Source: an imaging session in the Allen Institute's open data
# Volleys in stillness: what one visual cortex neuron receives, and what it answers

The strongest moments of input to this neuron were seldom timed by what was on the screen. About five times a minute, while the mouse sat still, glutamate arrived across the imaged dendrites at once, peaked at about three times its average, and was gone within a tenth of a second. These volleys came during films, during gratings and on plain grey. They nearly stopped when the mouse moved. The cell body responded to them, yet nearly nine in ten of its large responses came at other times, with smaller rises in glutamate. The excitation seen on these branches was a real but partial guide to the output.

## The cell and the experiment

A pyramidal neuron in layer 2/3 of primary visual cortex collects thousands of excitatory synapses, mostly on small protrusions called spines. They come from neighbouring cells, from layer 4, which relays signals from the thalamus, and from more distant areas. Each releases glutamate. The neuron combines this excitation with inhibition and turns the result into spikes.

Here both sides of that conversion were watched in one neuron in the left visual cortex of a 15-week-old male mouse. Its cell body, or soma, lay about 170 µm deep. Its depth and spiny branches suggest a layer 2/3 pyramidal cell. A green sensor on its surface, iGluSnFR4f, reported arriving glutamate. This sensor can detect release from single spikes and fades in about 26 ms (Aggarwal and colleagues, Nature Methods, 2025). A red sensor, RCaMP3, reported calcium in the soma, an indirect measure of firing.

Two planes about 25 µm apart were scanned about 120 times a second for 64 minutes. They held 151 usable glutamate sites on 11 patches of dendrite. In the upper plane the sites lay 16 to 87 µm from the soma. A site is a putative synapse, and the dimmer ones carry much noise. That noise counts toward each site's average, so the relative increases given below are probably underestimates.

The mouse had no task. It was head-fixed on a disc and moved for 14% of the session. It saw gratings drifting in eight directions, 20 times each, with grey between them. It also saw five repeats each of three clips from the film Touch of Evil, of shuffled versions of those clips, and of a five-minute movie of "zebra noise", a pattern of shifting stripes. Visual inputs reached half their peak about 100 ms after a grating appeared, and their timing held to within about 15 ms across the zebra repeats.

## Input arrives in brief volleys across the tree

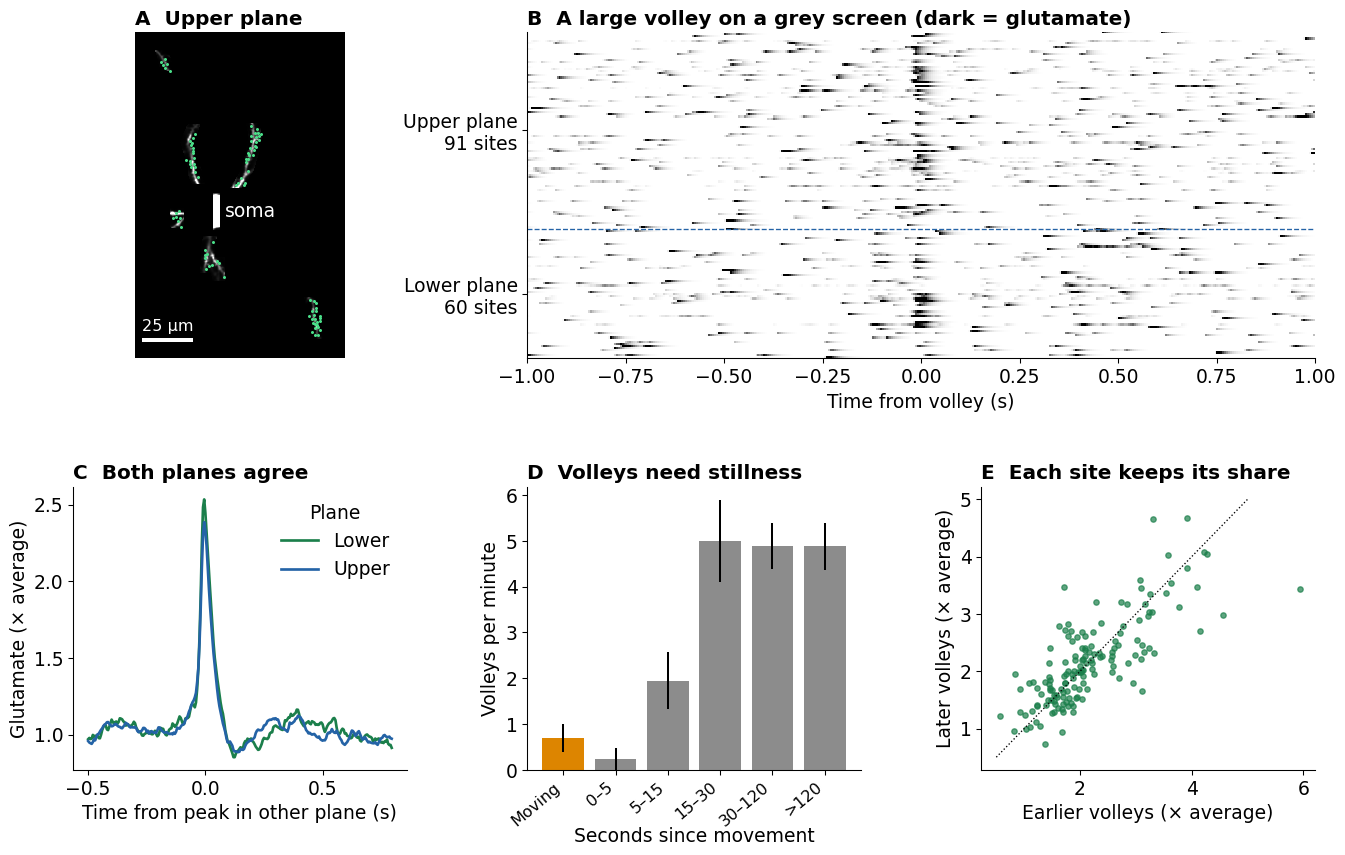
The pooled glutamate signal made 232 sharp excursions that exceeded seven times the standard deviation expected from independent sites. These are the volleys. When the sites were shifted in time relative to one another, none remained. The average volley peaked at 3.2 times the mean glutamate signal and was 50 ms wide at half height. Part of that width belongs to the sensor, so the release itself was briefer. Volleys were the top of a continuous range of smaller surges, and their excess made up only about 1% of the session's total signal.

Every imaged patch took part. When the largest surges were picked from one plane alone, the other plane rose to about 2.5 times its average at the same moment (panel C). Of the 151 sites, 133 rose reliably in volleys identified from the remaining sites. Any one volley drew on a subset: typically 17% of sites, and at most 40%, reached a level they exceeded only 5% of the time overall. Spots at the edges of the patches also rose, though less, so some of the signal may be glutamate spilling from other synapses.

Volleys sometimes came in pairs. Nineteen were followed by another after 0.3 to 0.55 seconds, and hardly any in the quarter second after that. Between the first volley and the time of this echo, glutamate dipped below its average.

A jolt of the tissue is an unlikely explanation. Volleys were rare when the mouse moved. During a volley, the soma's green brightness changed by less than 1% while its red calcium signal rose by 7%.

The probable source is a short burst of firing in the surrounding cortical network. Electrical recordings in visual cortex show that one cell's synaptic currents follow the activity of the local population, with excitation just ahead of inhibition (Haider and colleagues, Neuron, 2016). Recurrent excitation cut short by inhibition would give this spike-and-dip shape, though the axons' origins were not identified here.

## Stillness permits the volleys

Volleys occurred 4.9 times a minute once the mouse had been still for 15 seconds, and 0.7 times a minute while it moved (panel D). They stayed away after the wheel stopped. Only one occurred in 250 seconds pooled from the first five seconds after movement. The rate recovered to about 2 a minute over the next ten seconds and was fully back by 15 to 30 seconds. This slow return points to a brain state that outlasts the movement.

Movement changed the timing of excitation more than its amount. The average glutamate signal was 6% higher during movement, while the correlation between sites in different planes fell by more than half. Arousal signals such as noradrenaline are known to reduce cortical synchrony (Reitman and colleagues, Nature Neuroscience, 2023), and they are a likely cause here. The volley rate in stillness also rose from 3.3 a minute in the first half of the session to 6.2 in the second. Growing drowsiness would explain that, but there was no pupil measurement to test it.

Vision did have some influence. In settled stillness, volleys came 3.2 times a minute on grey, 3.4 during zebra noise, about 6 during natural and shuffled films alike, and 8.3 during gratings. The grey figure rests on just ten events. The differences also belonged to the second half of the session: in the first, zebra noise, natural films and gratings all gave 2 to 3 a minute.

The abrupt start of zebra noise set off a volley on four of five occasions, 130 to 325 ms later, whereas none of 29 film starts did. Within a movie, however, volleys did not return at the same moments on different repeats more often than chance. A stimulus could tip the network into a volley, but the ongoing scene did not schedule them.

## The same scattered inputs take part with or without a stimulus

Each site had a characteristic share in the volleys. Over a tenth of a second, the median site doubled its signal, and the middle 90% of sites ranged from 1.1 to 3.4 times their average. The ranking was stable between earlier and later volleys, with a correlation of 0.77 (panel E).

The broader pattern of shared fluctuation was also nearly the same on grey as during stimulation. The sites' contributions to it correlated at 0.92 between the two conditions. Some of this stability may reflect how clearly each site could be seen. Sites that joined volleys strongly tended to respond more to gratings (correlation 0.33), but those that followed zebra noise joined no more strongly than the rest.

Strong participants were not grouped along the dendrite. Sites within 5 µm of each other had unrelated shares, and the patches did not differ detectably. Moment-to-moment correlations were small everywhere: 0.029 for sites less than 2 µm apart, 0.016 for sites more than 16 µm apart on the same patch, and 0.018 across patches in one plane. Between planes, which share less optical noise, the value was 0.008. The slight excess among close neighbours could be spilled light or glutamate. The main shared pattern accounted for only 2.5% of the measured variance, against 0.7% by chance.

The sites thus appeared loosely coupled, and were briefly swept together. Noise hides some of their coupling, since the brightest quarter were more than twice as correlated between planes as sites in general. A site's share probably reflects how tightly its parent neuron is tied into the local network, wherever its axon happens to land.

## The soma answers volleys, but most large responses come without one

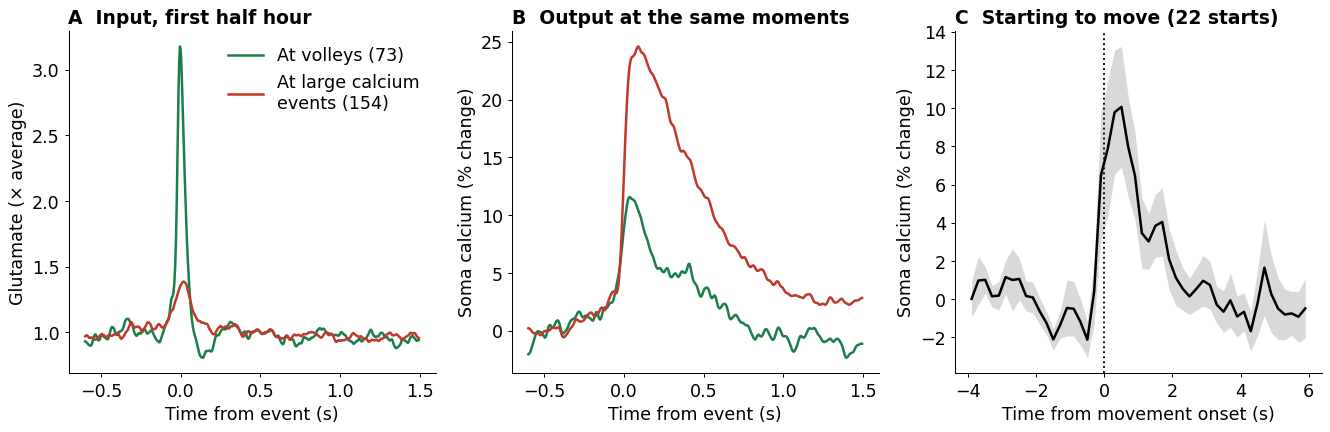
The soma's calcium signal was clearest in the first half hour, so this comparison uses that period. Volleys did reach the output. Calcium rose after 93% of the 73 volleys, peaking about 12% above baseline on average and falling halfway back in about 165 ms. Bigger surges of glutamate gave bigger calcium steps.

The soma also produced 154 large calcium events, defined as rises above 12% that survive smoothing over a few hundred milliseconds. These probably represent bursts of spikes. They averaged 25% and took about 440 ms to fall halfway. They grew steadily more likely with the size of the input, accompanying 3% of the smallest surges, 8% of middling ones and 14% of those just short of a volley. A quarter of volleys came with such an event, six times the chance rate. Seen from the output side, however, only 18 of the 154 large events, or 12%, began within a quarter second of a volley.

At the average large event, pooled glutamate rose to 1.4 times its mean, for about 120 ms. Uncertainty in the timing of calcium blurs that average, but even taken one by one, the median event's input peak rose only half as far above the mean as the smallest volley.

Part of the explanation is simple: volleys were rare and modest surges were common, so modest surges accompanied most of the output. Bursts may also need a particular set of strong synapses, or input to the apical dendrite, which this small sample would largely miss. As for the volleys that brought no burst, a network-wide surge probably recruits inhibitory cells too, which would close the window for firing almost as soon as it opens. Neither inhibition nor voltage was measured, so these mechanisms remain guesses. Part of the small, fast calcium response to volleys might also come from surrounding tissue.

## The neuron responds when the mouse sets off

Movement suppressed volleys without suppressing the cell. At 22 starts from rest, somatic calcium rose by an average of 8% over the first second (panel C above). It rose at 16 of those starts, and the mean was still 5% without the two largest responses. The soma's green signal fell slightly at the same time, which argues against a shift in focus as the cause. Calcium was back at baseline within about three seconds. Pooled glutamate rose by only 12% in that first second.

Large calcium events were about 1.6 times as frequent during movement as during stillness, but the excess came almost entirely from the starts. Over the session, they occurred about 15 times a minute in the two seconds around a start, 4 times a minute as movement continued, and 3.5 times a minute in stillness. The cell marked the transition, then returned to about its resting rate with few volleys to help it. The modest rise in excitation, a brief release from inhibition or a direct effect of arousal signals could each contribute to the response at the start.

Individual inputs went both ways during movement: 49 rose, by a median of 20%, and 13 fell, by a median of 14%. These changes partly tracked changes in resting brightness, so tissue displacement may account for some of them.

## A tuned cell sits on an untuned sum

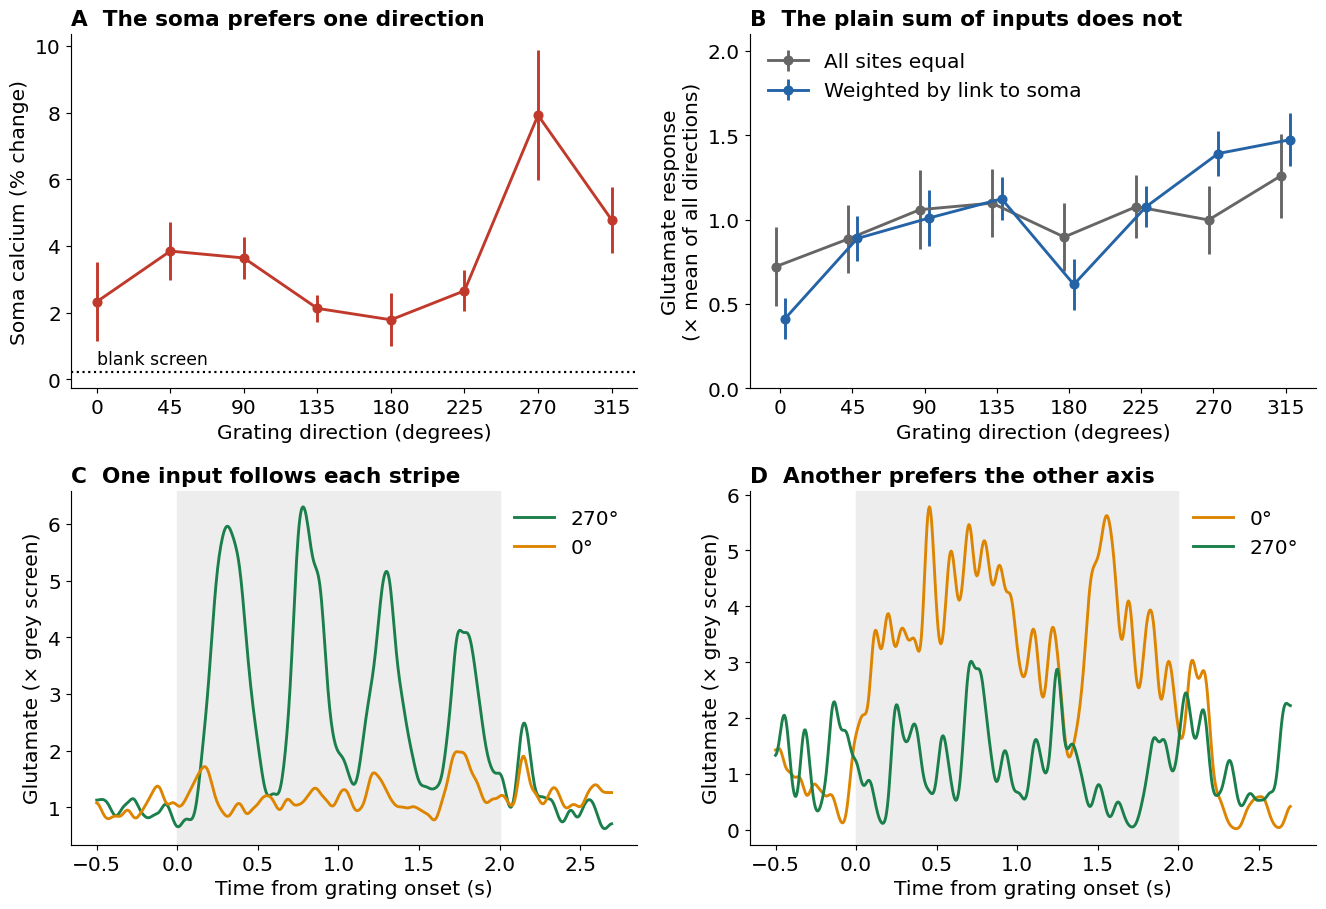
The soma preferred gratings drifting in the direction labelled 270°. Calcium averaged 7.9% above baseline for that direction, 3.6% for the opposite one, about 2% at right angles and 0.2% for a blank screen. One very large response, as the mouse set off, inflates the peak. With the mouse still, 270° gave 5.9% and its opposite 3.4%. The same direction won in odd and even sets of trials. The responses varied widely, however, and when each trial was measured against its own short preceding baseline, 270° still led but the tuning was no longer statistically reliable.

Gratings raised glutamate at 44 of the 151 sites, by a median of 25%, and lowered it at only two. About four sites had a clear preference among directions once slow drift was allowed for, and a similar number were borderline. Nineteen pulsed in time with the passing stripes. Added together, the sites rose by 11% and showed no detectable preference. The soma's favourite direction raised them by 10%. Nothing like the soma's roughly twofold preference was present, though a small bias could hide in the noise and be magnified by the threshold for firing.

The clearest inputs had preferences of their own. One spine-like site, 29 µm from the soma, was broadly tuned: it tripled its signal for 270° and the two neighbouring directions, nearly doubled it for four others, and barely responded to 0°. At 270° it pulsed once for every stripe, with peaks falling from about six to four times baseline over four cycles (panel C). This resembles a simple cell, a cortical neuron sensitive to the exact position of light and dark bars. Another site rose about threefold for both directions along the perpendicular axis and changed little for the soma's favourite (panel D).

The movies gave an independent way to ask which inputs go with the output. Each site was weighted by how well it predicted somatic calcium during movies alone. The stripe-following site received the largest weight of all 151. With these weights, the summed grating response became tuned, favouring 270° and 315° (panel B). Its curve correlated with the soma's at 0.68, against 0.26 for the plain sum. Randomly reassigned weights did as well 3% of the time. Without the top site, the correlation was 0.59.

This suggests that the cell's preference is shared by a minority of inputs within a mixed crowd. It fits work in mouse visual cortex showing that similarly tuned neurons make the strongest connections, although in ferrets the combined drive of weak and strong synapses matters more (both discussed by Buchholz and colleagues, PLoS Computational Biology, 2023). The weights here measure co-activity and favour clearly seen sites. They do not measure synaptic strength or show that these inputs cause the tuning.

## The inputs follow zebra noise and barely follow the films

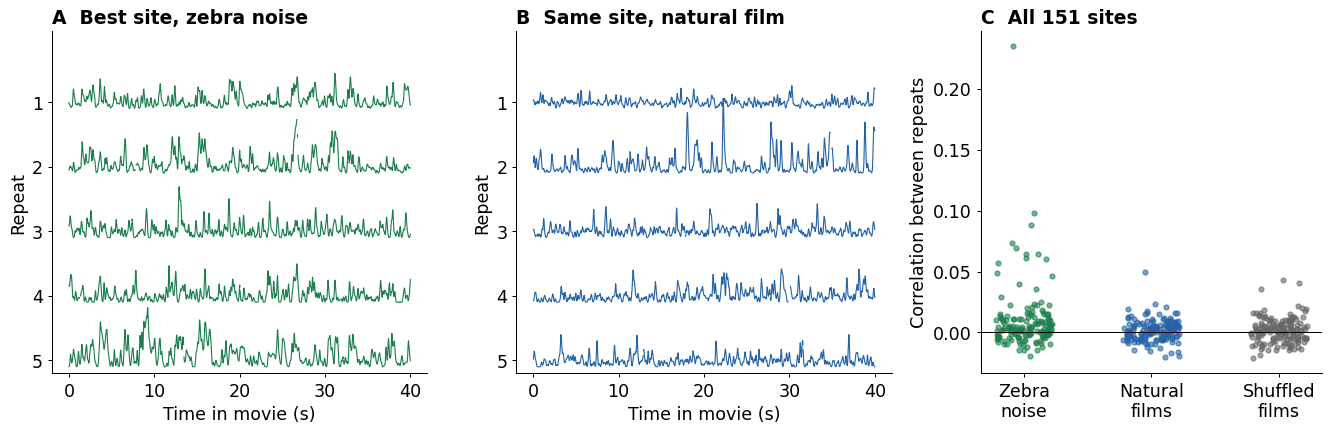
Thirty-two sites, about one in five, repeated their pattern of activity across showings of zebra noise. With three minutes of each kind of movie, for a fair comparison, 22 sites followed zebra noise, one followed the natural films and three followed the shuffled films.

Even the zebra responses were faint on single trials. The median correlation between repeats among the 32 sites was 0.03. The best site, again the stripe-following one, reached 0.22 over the whole zebra movie, compared with 0.05 for natural films. Sites chosen on one part of the zebra movie were six times as repeatable on its other part as on the films. The soma agreed with its inputs: it followed zebra noise weakly but significantly, at 0.04, and followed neither kind of film detectably.

The films were interleaved with zebra noise throughout the hour, so fading cannot explain the gap. Neither slower time scales nor timing offsets uncovered a hidden film response. The films did raise activity at the zebra-following sites to about 10% above grey, against 17% for zebra noise. Their repeatability improved a little around movement but remained far below that for zebra noise.

A plausible guess is that these inputs need strong, moving edges, and that the films supplied few in the part of the screen this cell sees. Eye movements or drowsiness may have weakened the responses further. The result should not be read as general indifference of visual cortex to natural scenes.

## How far this goes

These are measurements from one neuron in one mouse, covering a small fraction of its synapses. Responsive sites tended to be the brighter ones, so the responsive fractions are probably lower bounds. The largest somatic calcium signals shrank from about 67% to 18% over the hour, while the soma's resting brightness fell by about a quarter in red and a fifth in green. Bleaching of the red sensor and a real fall in firing cannot be told apart.

Within those limits, the cell received two kinds of excitation. One was a brief, widespread volley that depended on behavioural state. The other was a faint visual signal, clear at a minority of sites. The soma responded to both, and most of its large responses came without a volley.

